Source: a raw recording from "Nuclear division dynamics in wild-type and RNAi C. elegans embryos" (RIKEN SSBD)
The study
A collection of 3D time-lapse DIC recordings of early C. elegans embryos, either wild type or with one gene silenced by RNAi, made to measure nuclear division dynamics.

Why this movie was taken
It is one of several wild-type (N2) recordings in the collection, with no gene silenced. It was not chosen for what it shows and may be uneventful. Imaging is label-free DIC, so there is no fluorescent marker; contrast comes from optical differences within the embryo and brightness is not a measure of any molecule. The six panels are six focal planes of the same embryo, 3.5 µm apart, in reading order (three across, two down), so a nucleus can pass from one panel to the next. No projection is described. Scale 0.158 µm per pixel. There are 180 frames, 40 s apart, from 0 to 119.3 min; time since fertilisation is not recorded, and no clock or scale bar is visible in the two frames checked. Anterior is not marked. Each frame was shrunk and divided by its median brightness, so overall brightness changes over time cannot be read. 17 frames are missing from this copy and are black; these are gaps in the copy, not events in the embryo.

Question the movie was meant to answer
When and where do nuclei divide in an untreated early embryo, and how do their number, position and appearance change over time?

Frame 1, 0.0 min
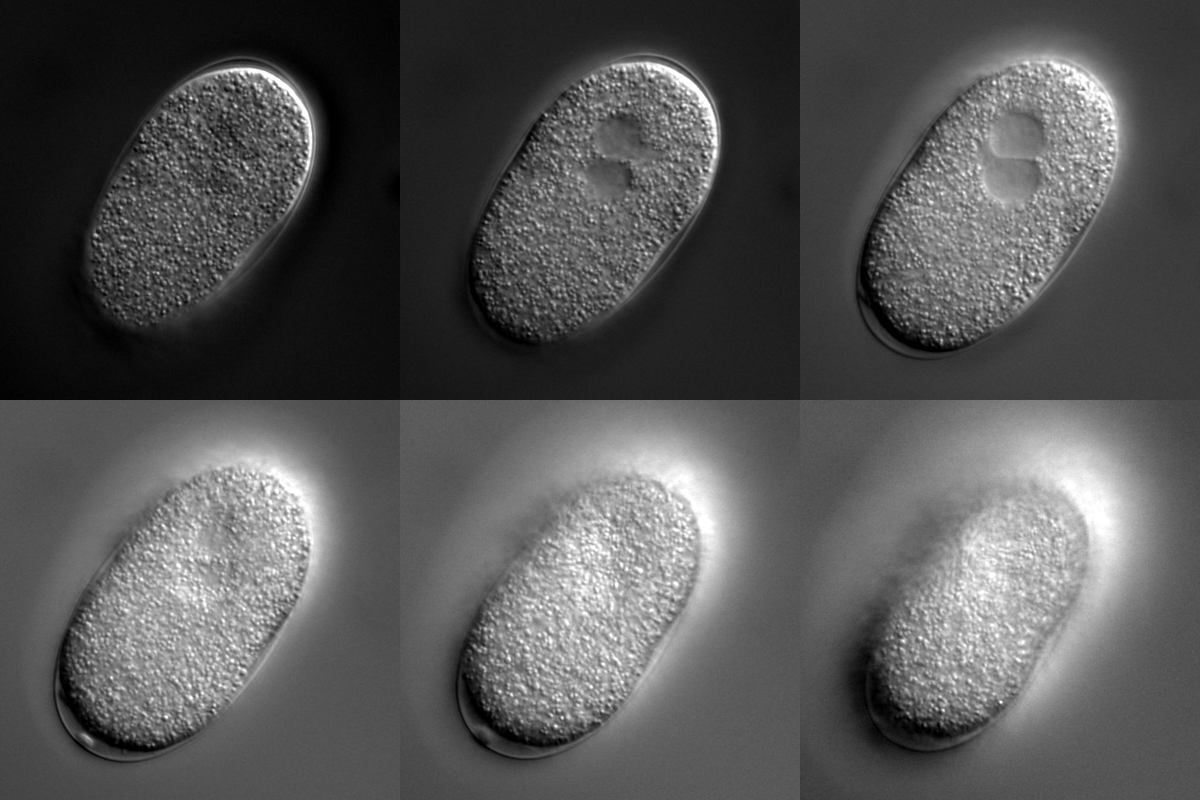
This is a one-cell *C. elegans* zygote inside its eggshell, caught as the maternal and paternal pronuclei meet. Yolk granules and other organelles roughen the cytoplasm in DIC, while the pronuclei exclude them and so stand out as two smooth discs, pressed together in the second and third planes. Both lie in one half of the cell, and no furrow divides it.

In this species, sperm entry normally sets the posterior end. The oocyte pronucleus migrates there on microtubules, pulled by dynein toward the sperm-derived centrosomes, and meeting occurs in the posterior half. The end nearer the pronuclei is therefore probably posterior. A small body between the cell and the eggshell at the opposite end is probably a polar body, which would support that reading.

From other work, the joined pronuclei then centre and rotate, their envelopes break down, and a spindle forms. PAR polarity shifts that spindle posteriorly, so the cell divides into a larger AB and a smaller P1, which later divide out of step. With no gene silenced, this recording can show the untreated timing and placement of those divisions. For now the pronuclear outlines are still sharp, so the envelopes are probably largely intact and the first mitosis has not visibly begun.

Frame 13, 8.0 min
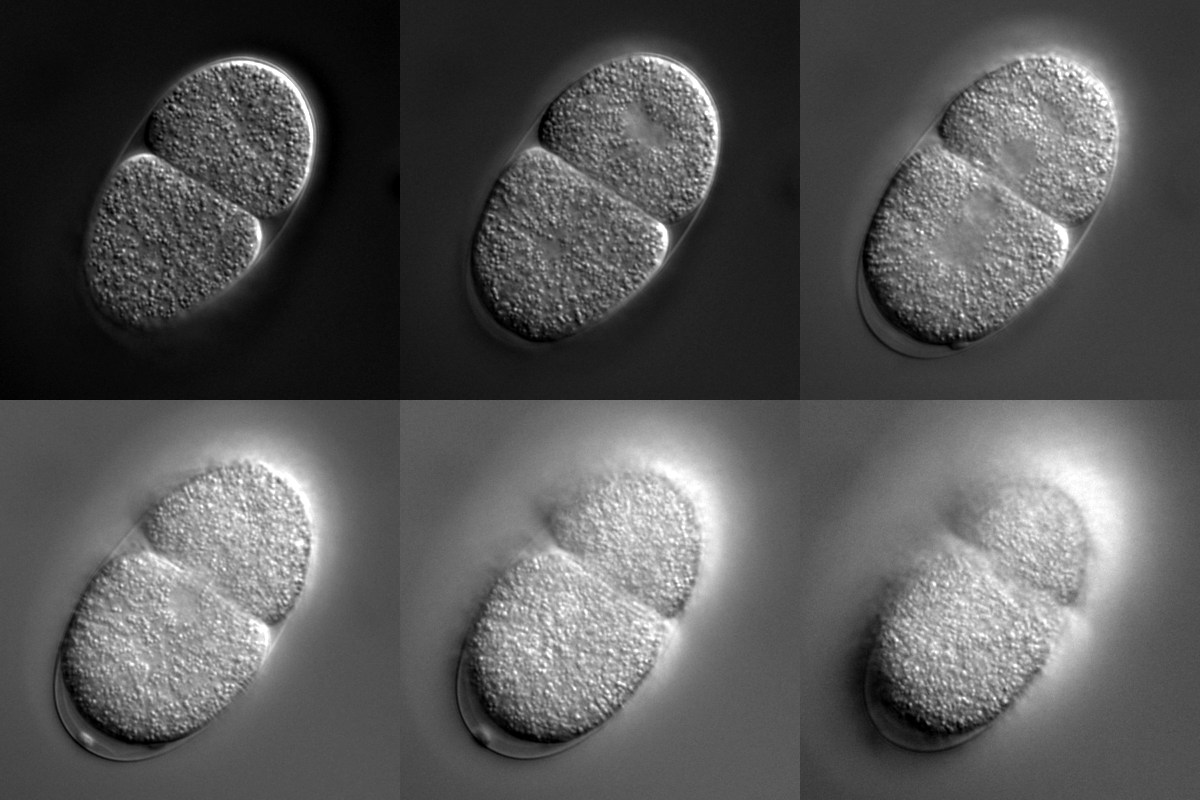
The zygote has completed its first, unequal division. Within 1.3 min the joined pronuclei reached mid-cell and turned until they lay side by side across the long axis. This probably lined up the centrosomes, which normally sit at the edges of the pronuclear interface, along that axis. By 4.0 min the sharp pronuclear outlines had gone, and the spindle excluded granules along the long axis. It had lengthened strongly by 5.3 min, consistent with anaphase. A furrow was deep by 6.7 min and separated the daughters by 8.0 min.

The daughter at the polar-body end is larger, supporting the earlier axis: it is probably AB, and the smaller one P1. Stronger posterior cortical dynein pulling, set by PAR polarity, is known to displace the spindle and produce this inequality.

In each daughter a small smooth nucleus now lies near the new boundary, probably with its envelope re-forming. The granule-poor zone on its far side is probably the centrosome region.

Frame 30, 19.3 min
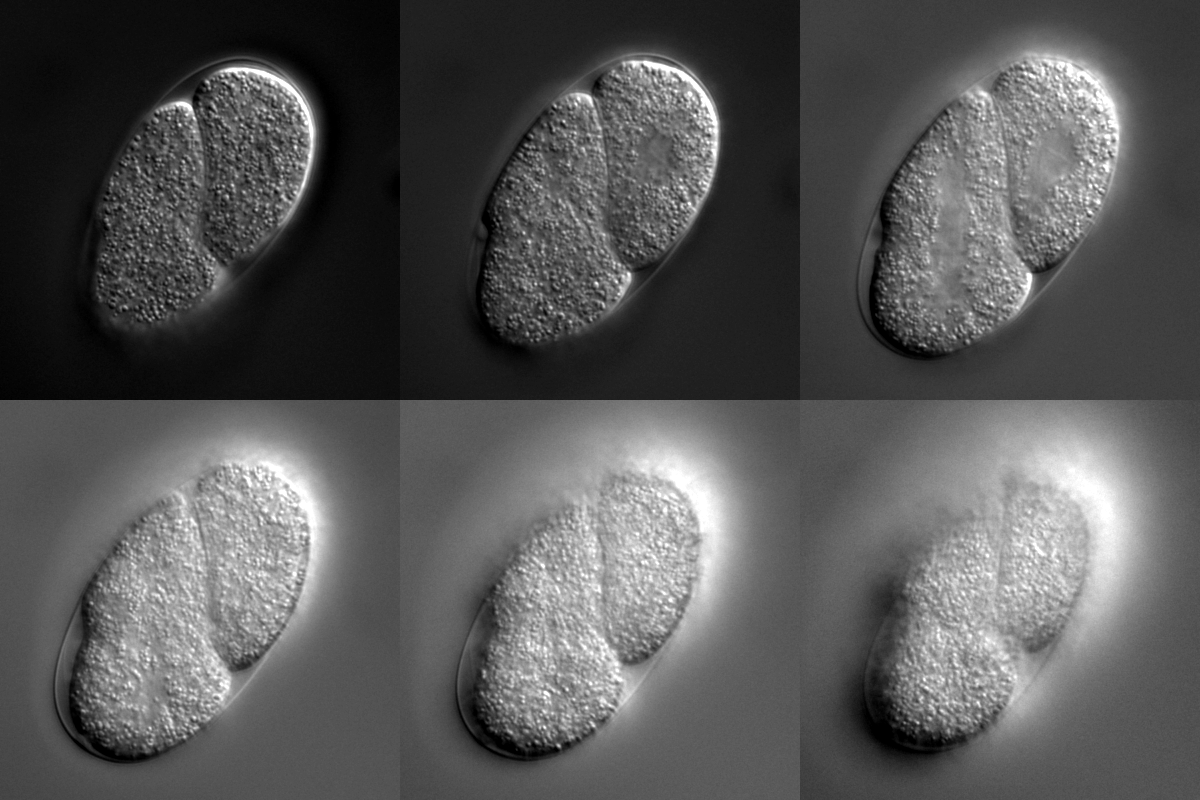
AB is now dividing, ahead of P1. From 8.0 to 15.3 min both cells rebuilt interphase nuclei, which swelled into large smooth discs. This swelling fits nuclear import and chromatin decondensation. AB's nucleus moved about 6 µm from the new boundary to its cell centre, but P1's first travelled about 9 µm posteriorly, past the cell centre by 13-14 min, and then came back about 4 µm. The nucleus probably first followed its centrosomes, which lay near the posterior cortex after the first division, and was then recentred by microtubule forces.

By 17.3 min AB's nucleus had shrunk and its edge blurred, consistent with envelope breakdown, while P1's stayed rounder and sharper. In AB's deeper planes granules radiated around a small clear spot, probably an aster seen nearly end-on. Its spindle may therefore have begun steeply tilted to the imaging plane. At 19.3 min a long granule-free spindle region runs through the stretched AB, which is pinching on opposite sides, consistent with anaphase and early cytokinesis. Confinement by the eggshell probably forced the elongating spindle to skew, driving one end of AB alongside P1.

P1's nuclear outline is now indistinct, so it has probably entered mitosis. Its lag is known to reflect PAR-dependent differences in cell-cycle regulators and checkpoint activity.

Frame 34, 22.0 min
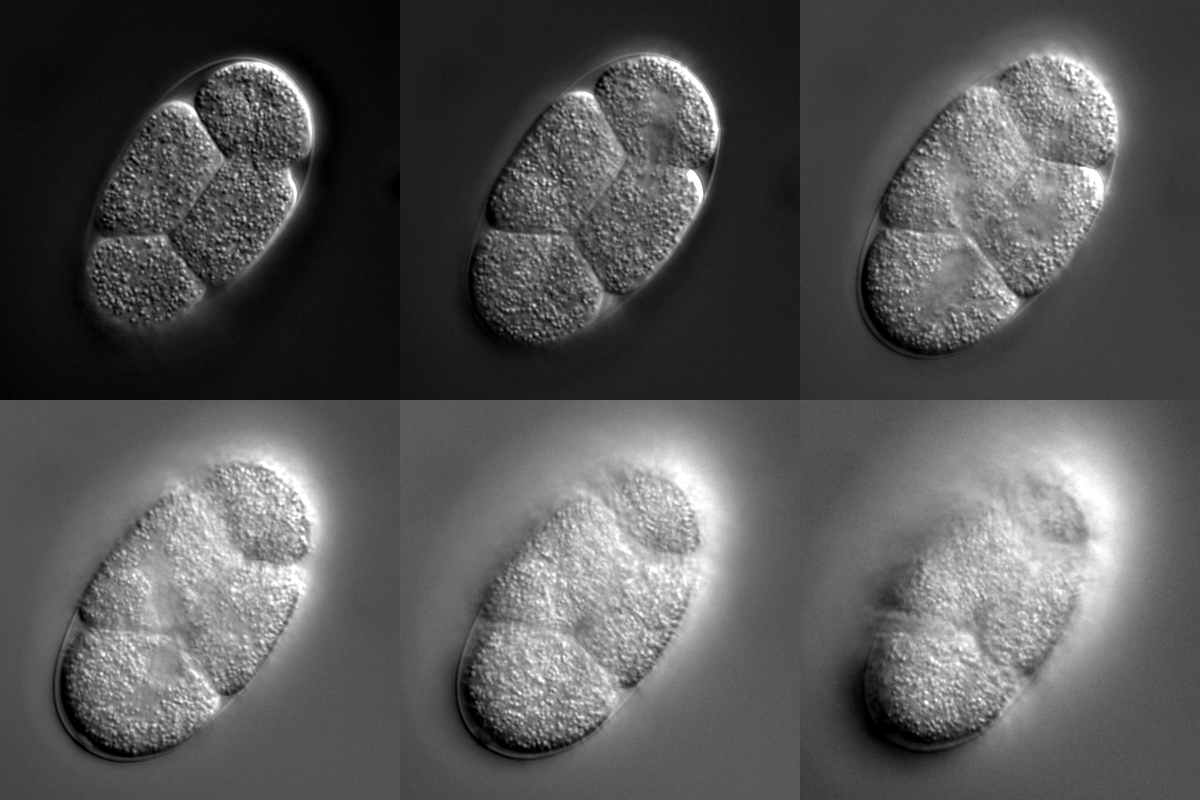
AB and then P1 complete cytokinesis, giving a four-cell embryo with two body axes laid out. AB's furrow closes by 20.7 min, while P1 is still one cell with a granule-free spindle along its length. P1's furrow appears first in the deeper planes at 21.3 min and separates its daughters by 22.0 min, about 2 min behind AB, which confirms that P1 had entered mitosis. P1 divides unequally, leaving a smaller cell at the end, probably P2, and a larger EMS. PAR polarity, re-established in P1, is known to set this asymmetry.

The cells pack into a diamond, with ABp and EMS touching between ABa and P2, as AB's skewed spindle predicted. ABp therefore marks dorsal and EMS ventral. In other work, P2's contacts carry Notch signals to ABp and Wnt signals to EMS; neither is visible here.

A small smooth disc in ABa, near its inner boundary, is probably its re-forming nucleus.

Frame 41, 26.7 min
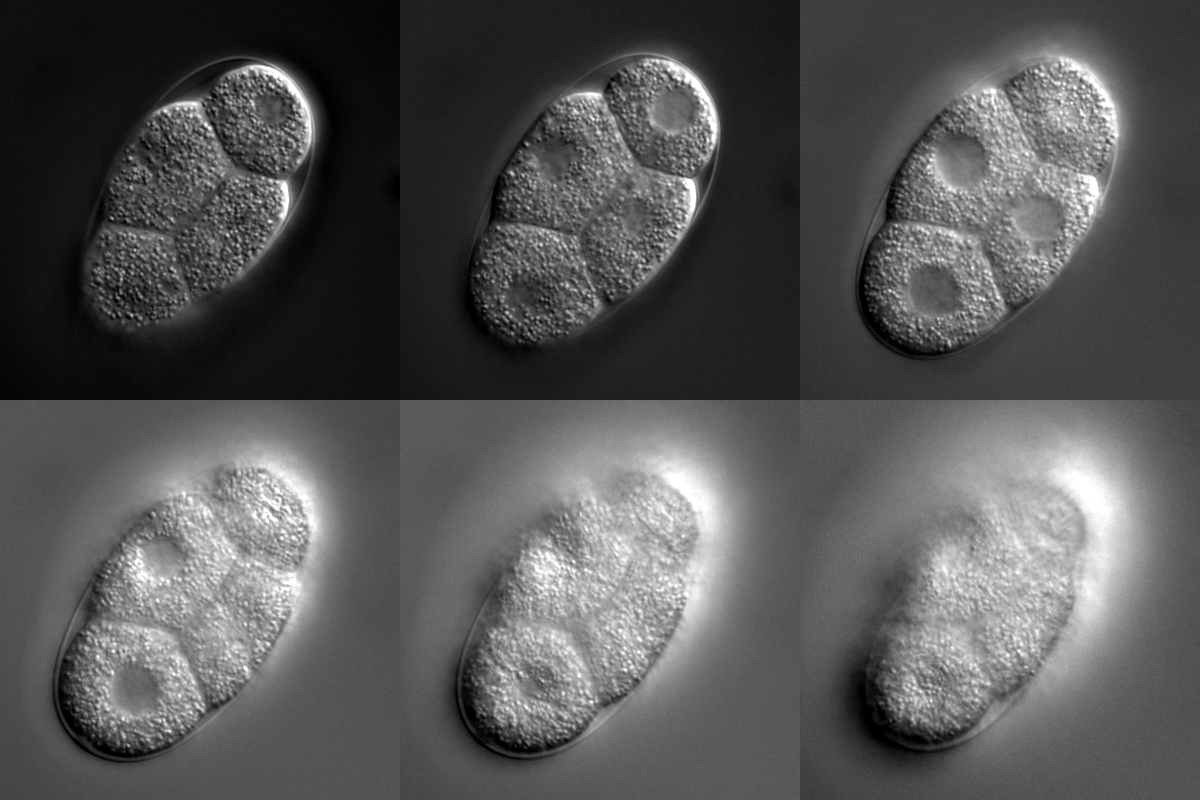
All four cells have left mitosis and rebuilt interphase nuclei. ABa's nucleus is small and close to its inner boundary at 22.7 min, but by 24.0 min ABa and ABp both hold larger smooth discs, ahead of those in EMS and P2. By 26.0 min each cell has a distinct nucleus. AB's roughly 2 min lead has therefore carried into the reassembly of its daughters' nuclei. As before, the swelling fits nuclear import and chromatin decondensation. Early *C. elegans* cycles are known to pass almost directly from mitosis into S phase, so DNA is probably already replicating.

ABa's nucleus has moved toward its cell centre, with granules encircling it, and EMS's has moved away from the P2 boundary, again probably by microtubule forces. The diamond contacts persist while ABp and P2 round somewhat, probably as cortical tension reshapes them after cytokinesis.

All four nuclear outlines remain visible, and no spindle or furrow has appeared, so the third round of divisions has not visibly begun.

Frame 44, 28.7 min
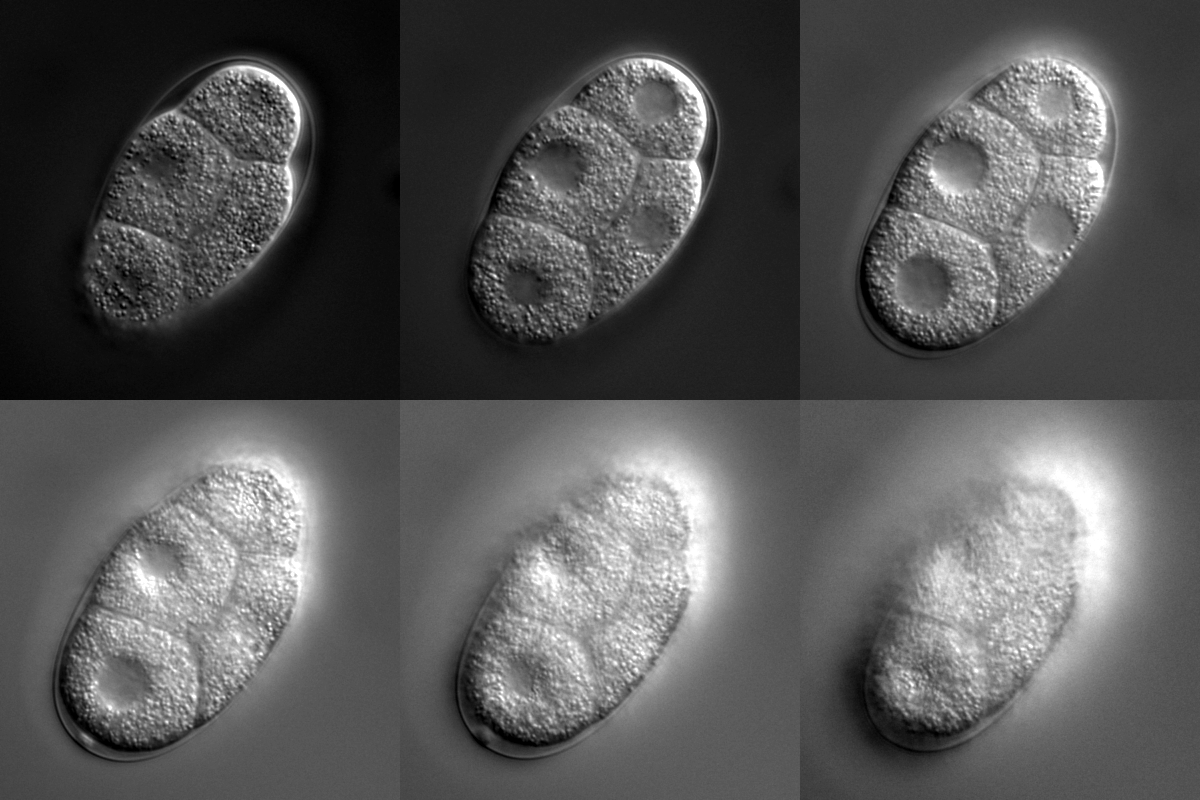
All four cells are still in interphase, but their contacts are remodelling as their nuclei shift. P2 was fairly round at 26.7 min. It now spreads along ABp's posterior side, partly filling the notch at the eggshell, while ABp bulges toward P2 and EMS so that its boundary with them becomes a smooth curve. The cells probably flatten together as cortical tension relaxes after cytokinesis and adhesion holds the contacts, with the shell limiting where they can spread. An early increase in ABp's tension before mitosis could also contribute. The broader P2–ABp interface is where Notch signalling is known to act, though the signal itself is not visible.

P2's nucleus moves deeper, becoming distinct in the third plane, while EMS's shifts toward its ventral cortex and shows better in the second. ABp's nucleus now spans the upper planes more clearly, from growth, movement or both. Centrosome-anchored microtubules probably drive these shifts. All four envelopes look intact, so AB's daughters have not visibly entered mitosis.

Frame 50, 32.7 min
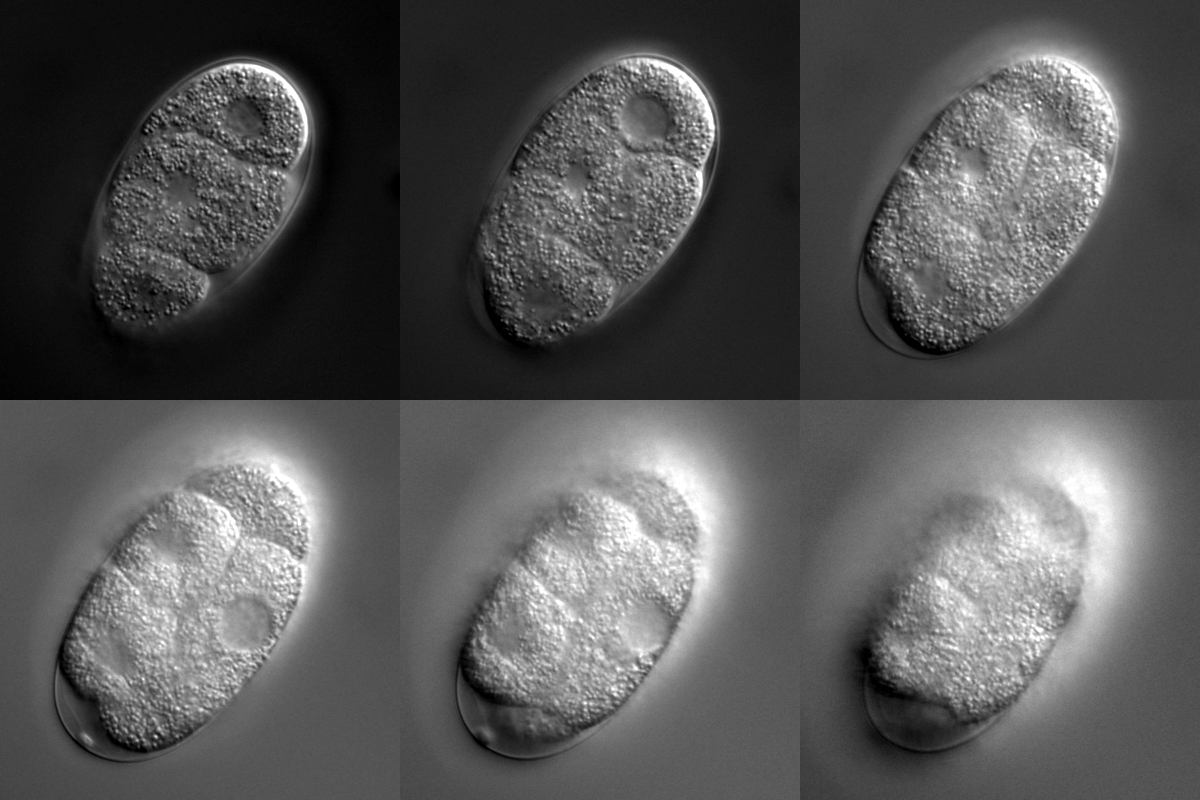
ABa and ABp have entered mitosis nearly together and are dividing through the depth of the embryo. Their nuclei shrink and their edges soften by 30.7-31.3 min, consistent with envelope breakdown. By 32.7 min the discs are gone, and in both cells a granule-poor region shifts posteriorly from shallower to deeper planes, probably two roughly parallel, tilted spindles in elongation.

ABp's deep portion bulges toward P2, while ABa's withdraws from the anterior shell and its outline notches, probably as a furrow starts. The depth axis here is left-right, so these divisions should produce left and right daughters. In other work, chiral actomyosin flows skew them, placing left daughters anteriorly; the matching tilts fit that, although the flows are not visible.

P2's nucleus rises into the first two planes and EMS's sinks to the fourth and fifth, probably partly displaced by the stretching neighbours. Both remain smooth and distinct, so EMS and P2 again lag the AB lineage.

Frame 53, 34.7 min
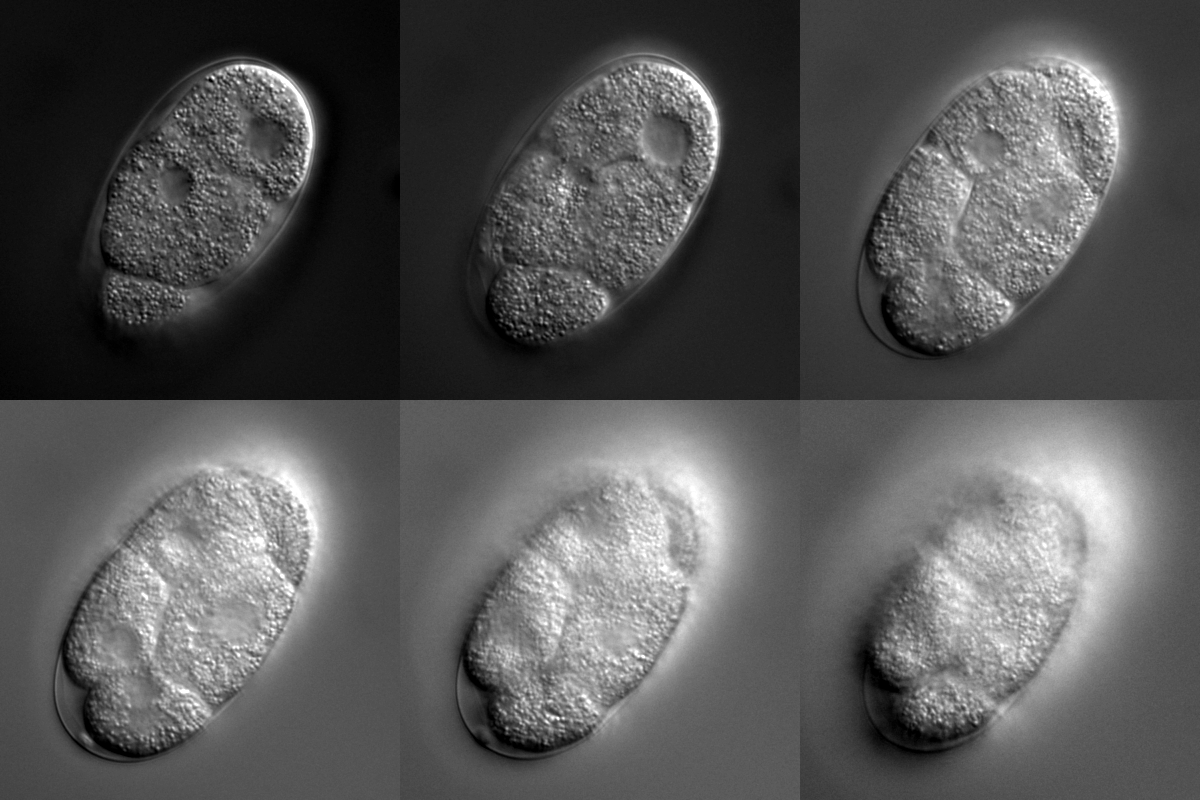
ABa and ABp have finished dividing into left and right daughters, giving a six-cell embryo. New boundaries separate the daughters at 34.7 min, and their small smooth nuclei are re-forming. ABp's shallow daughter has its nucleus in the first plane, more anterior than its deeper sister's in the third, as the tilted spindles predicted. If shallow is left, these are ABpl and ABpr.

ABa's anterior daughter, probably ABal, spreads into the gap at the deep anterior end: a dome appears there by 33.3 min and a granular cell fills it by 34.7 min. Its sister, probably ABar, lies more posterior and dorsal. Chirally skewed division and repacking against the shell probably both contribute, placing daughters in different neighbourhoods for later signalling.

EMS has probably now entered mitosis. Its nucleus was sharp at 33.3 min but is now a blurred, stretched smooth region, consistent with envelope breakdown. P2's nucleus stays large and sharp, so it again lags, while ABpr's bulge probably squeezes its deep portion into a thin wedge.

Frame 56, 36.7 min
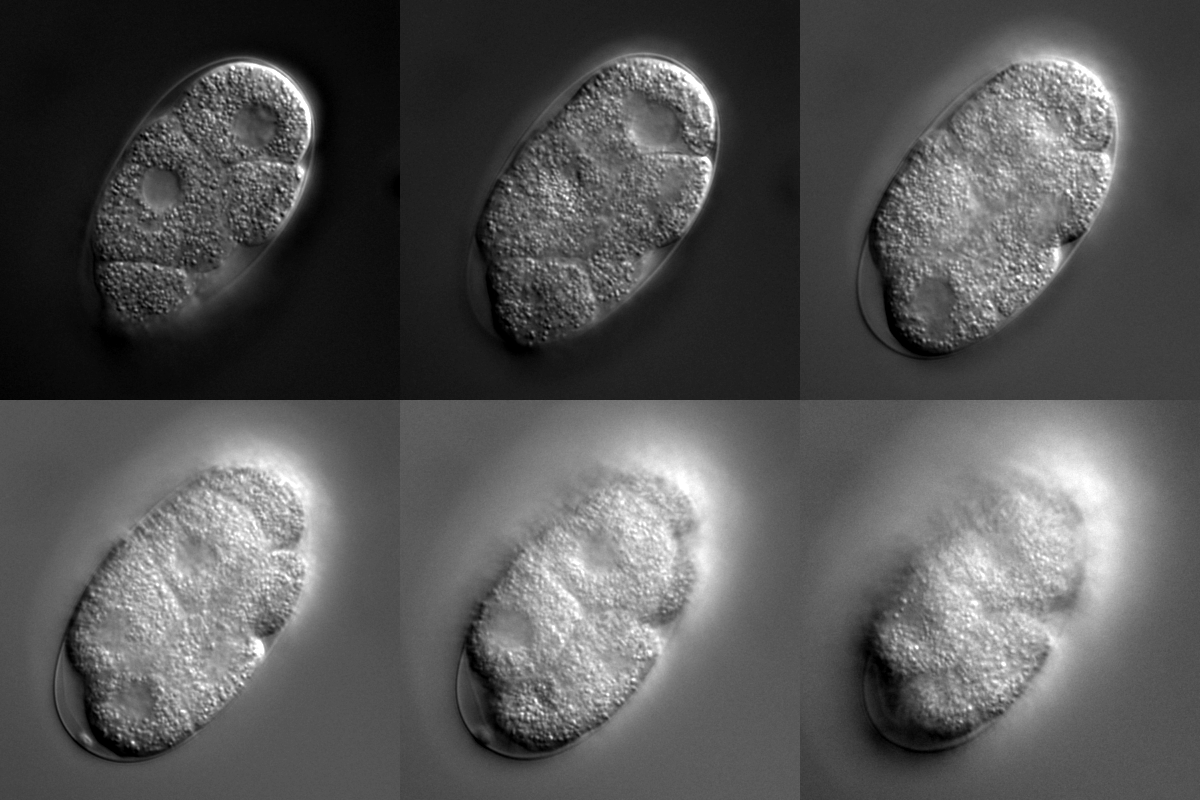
EMS is now dividing along the anterior-posterior axis. Its blurred nuclear region disperses by 36.0 min, and by 36.7 min a ventral furrow separates an anterior lobe, probably MS, from a posterior one, probably E. Complete closure is not visible. The position fits a spindle turned along this axis; in other work, P2's Wnt and Src signals orient it and make E the intestinal founder, while MS forms largely mesoderm.

P2 is still undivided. Its large nucleus stays in the first two planes but is becoming oval, its long axis running dorsal to ventral, which may be an early sign of the approaching mitosis.

The AB granddaughters are in interphase: ABpl's nucleus has enlarged and sharpened, consistent with import and decondensation. ABal's nucleus, at the anterior tip, sharpens into a disc in the third plane. The nuclei of ABar and ABpr have each sunk by about one plane, ABpr's reaching the fourth to fifth as that cell settles on the deep side behind ABar. The four cells are therefore still moving apart through the depth after their skewed divisions.

